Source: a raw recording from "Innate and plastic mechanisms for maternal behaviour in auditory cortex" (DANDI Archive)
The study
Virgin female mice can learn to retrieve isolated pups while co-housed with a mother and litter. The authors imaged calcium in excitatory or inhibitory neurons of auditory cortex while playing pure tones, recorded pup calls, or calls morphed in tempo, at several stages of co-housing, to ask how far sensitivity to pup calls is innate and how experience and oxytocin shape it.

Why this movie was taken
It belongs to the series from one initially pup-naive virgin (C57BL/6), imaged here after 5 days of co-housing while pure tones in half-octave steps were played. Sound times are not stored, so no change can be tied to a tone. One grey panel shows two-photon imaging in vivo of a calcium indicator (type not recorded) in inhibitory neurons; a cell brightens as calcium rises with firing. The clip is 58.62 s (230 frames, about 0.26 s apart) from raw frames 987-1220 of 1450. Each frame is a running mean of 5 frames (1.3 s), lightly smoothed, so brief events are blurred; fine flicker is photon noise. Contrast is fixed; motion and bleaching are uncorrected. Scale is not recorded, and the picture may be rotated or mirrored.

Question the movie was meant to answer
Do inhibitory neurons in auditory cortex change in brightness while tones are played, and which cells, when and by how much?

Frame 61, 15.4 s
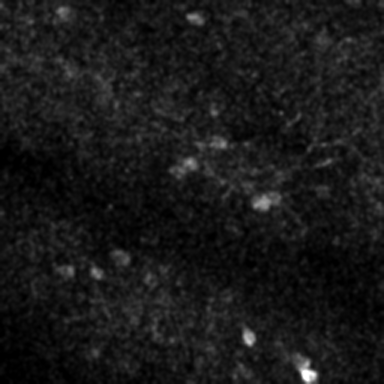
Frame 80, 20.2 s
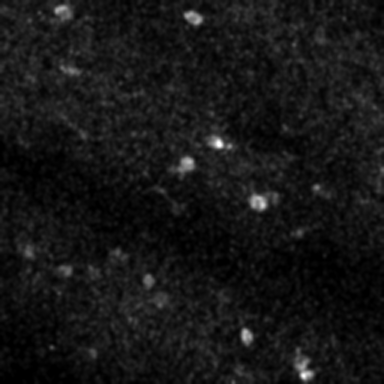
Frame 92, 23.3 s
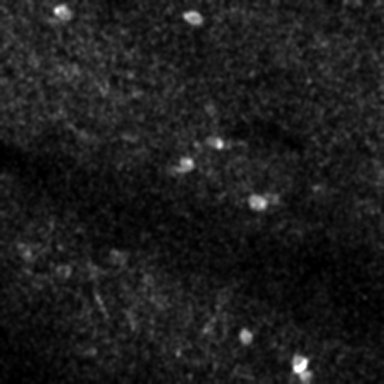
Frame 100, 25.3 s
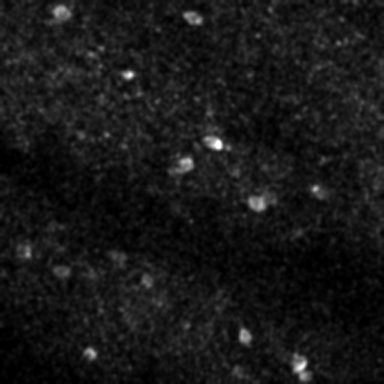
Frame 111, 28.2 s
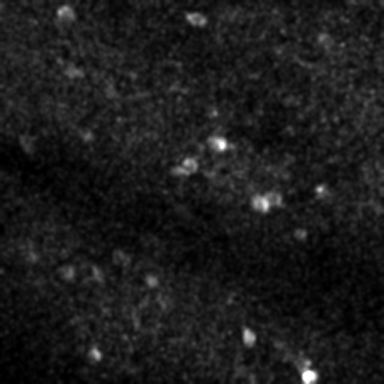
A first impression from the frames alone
A natural depth match suggests the upper central interneuron really switches between high and low calcium. Seen: during the sideways excursions similar faint landmarks return. A patch in the upper left tissue and a soma at the left edge of the band show at both 28.2 and 41.7-42.2 s, and a faint soma near the upper right shows at 15.4, 28.2 and 42 s. The upper central cell is bright at 28.2 s but dim at 15.4 and 42 s. Over the whole clip it is bright to about 10 s, faint to about 18 s, bright from 20 to 40 s, faint until 49 s, then bright to the end. Inference: if the landmarks mark nearly one depth, depth cannot explain the whole change, and the cell has states lasting about 10-20 s that outlast a single calcium transient. Against this, the spot above the soma is sharp at 16.6 and 42 s, when the cell is dim, and much weaker at 28.2 s, so the match is incomplete.

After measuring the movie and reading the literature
One inhibitory cell's dimming probably not just focus
In one short episode an inhibitory nerve cell in a mouse's hearing cortex was about five times dimmer while most neighbouring cells kept their brightness, which probably means lower activity rather than lost focus, but a small focus shift cannot be fully ruled out.

The decisive test, brightness of this cell at a known depth, cannot be run: there is no volume, no structural label, and only a 230-frame excerpt. What can be done is to match frames by their other contents, and that gives one usable episode in one cell.

Focus excursions are real. At 14.5-17.2 s dendrites appear, the spot above the soma rises 2.5-fold, and tissue texture matches other periods worst. The reader's 15.4 s comparison must be dropped. The 28 vs 42 s comparison is moderate: landmarks are present in both, but offsets and strengths differ, and 41.5-44 s is itself an excursion.

A better comparison lies at 46.2-48.6 s against 36-39 s. The upper-central cell is at 0.19 of its earlier signal. Of 20 measured structures only it and the right-hand cell fall below half, and left and right neighbours are at 1.03 and 0.92. Global texture similarity is 0.98 (bootstrap 0.94-1.01); the match to 50-53 s, when the cell is bright again, is also 0.98. Ten landmarks do not predict the cell.

Evidence against is not negligible. Near the cell the texture match is 0.91, below the 0.96 of two bright windows. The dim window resembles the 41-44 s excursion equally well. The three cells that dim most in the first excursion also dim here, and the two patterns correlate at 0.52. Background texture predicts the cell moderately (R2 0.39). A small or tilted focus change therefore keeps about one chance in five. It is less likely because the structures that rose in the excursion are near baseline here, and because the presumed same cell in the baseline movie changes 2.3-fold at texture similarity about 1.0.

'Switching between high and low states' is too strong. A two-level mixture is hardly better than one, and 20-24 s is intermediate. Bouts of 7-11 s above half range include stretches whose edges are set by excursions; repeated firing with fused indicator signal would suffice (inference). The 1.3 s running mean smooths edges but cannot create a low of several seconds; clipping understates the contrast; the excerpt limits the count.

Co-variation with the right-hand cell recurs in baseline (r 0.75 and 0.59), but the left neighbour joins there too (0.48), and shared depth is possible. Cause is untested: tone times, running and pupil are missing. The nearest opened paper shows V1 interneurons rising or falling with running (PMC5946730), and arousal also changes auditory cortex firing. What remains new is one further example. The source paper could not be opened.

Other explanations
1. Focus change, including a small or tilted one, explains all the dimmings: about 22%. For: same cells dim in the known excursion, weaker local match, texture prediction. Against: spot and left-band soma, which rise 2.5- and 1.5-fold in that excursion, are 1.11 and 1.19 in the dim window; left neighbour, 0.84 there, is 1.03; baseline repeat.
2. Bistable two-level cell: under 5%, a sub-case of real change. BIC difference about 2, intermediate levels.
3. Tone-locked bouts or arousal-driven bouts: causes within the best explanation, not testable, since sound times, running and pupil are absent.
4. Display scaling, bleaching, clipping or running mean: about 3%. Contrast is fixed, the cell recovers, clipping understates the change and a 1.3 s mean cannot make a low of several seconds.
5. Neither separable: remainder.

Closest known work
Nearest opened: PMC5946730 (passages): simultaneously imaged single interneurons in mouse V1 rise or fall with running speed. Same: slow calcium changes differing between neighbouring interneurons; differs: V1, identified types, running recorded.
PMC5030095 (passages): locomotion changes VIP, SST and PV calcium in V1; in-plane motion correction.
PMC8058405 (passages): auditory cortex, animals oscillate between low and high arousal; running raises spontaneous firing, more in narrow-spiking cells; electrophysiology.
PMC6751373 (passages): movement and VIP activation in auditory cortex.
PMC7318612 (passages): axial motion alters the apparent relation of VIP boutons to running; the artefact rival.
PMC8387235 (opened): related co-housing study, no match for the terms.
Abstracts only: PMC4337686, PMC9683790, PMC5105162, PMC10238096.
Left as new: only one more example, in auditory cortex of a co-housed virgin, without behaviour.

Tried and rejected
Raw texture similarity: dominated by noise and the running mean, replaced by split-half noise-corrected values. Those values exceed 1 at times (self 1.6-1.7 by construction), so they are estimates, not strict correlations. Sharpness (r 0.32), mean background (r 0.00), lateral offset (0.08, -0.15) and the spot (-0.08) as predictors of UC: weak. Bimodality: not supported. Decay fit 0.8 s at 40.6-43 s: not used as evidence, as it overlaps an excursion and averaging. My earlier statement that near neighbours changed under 10% holds against 36-39 s only. rec_15980910 as same-cell repeat: another field.

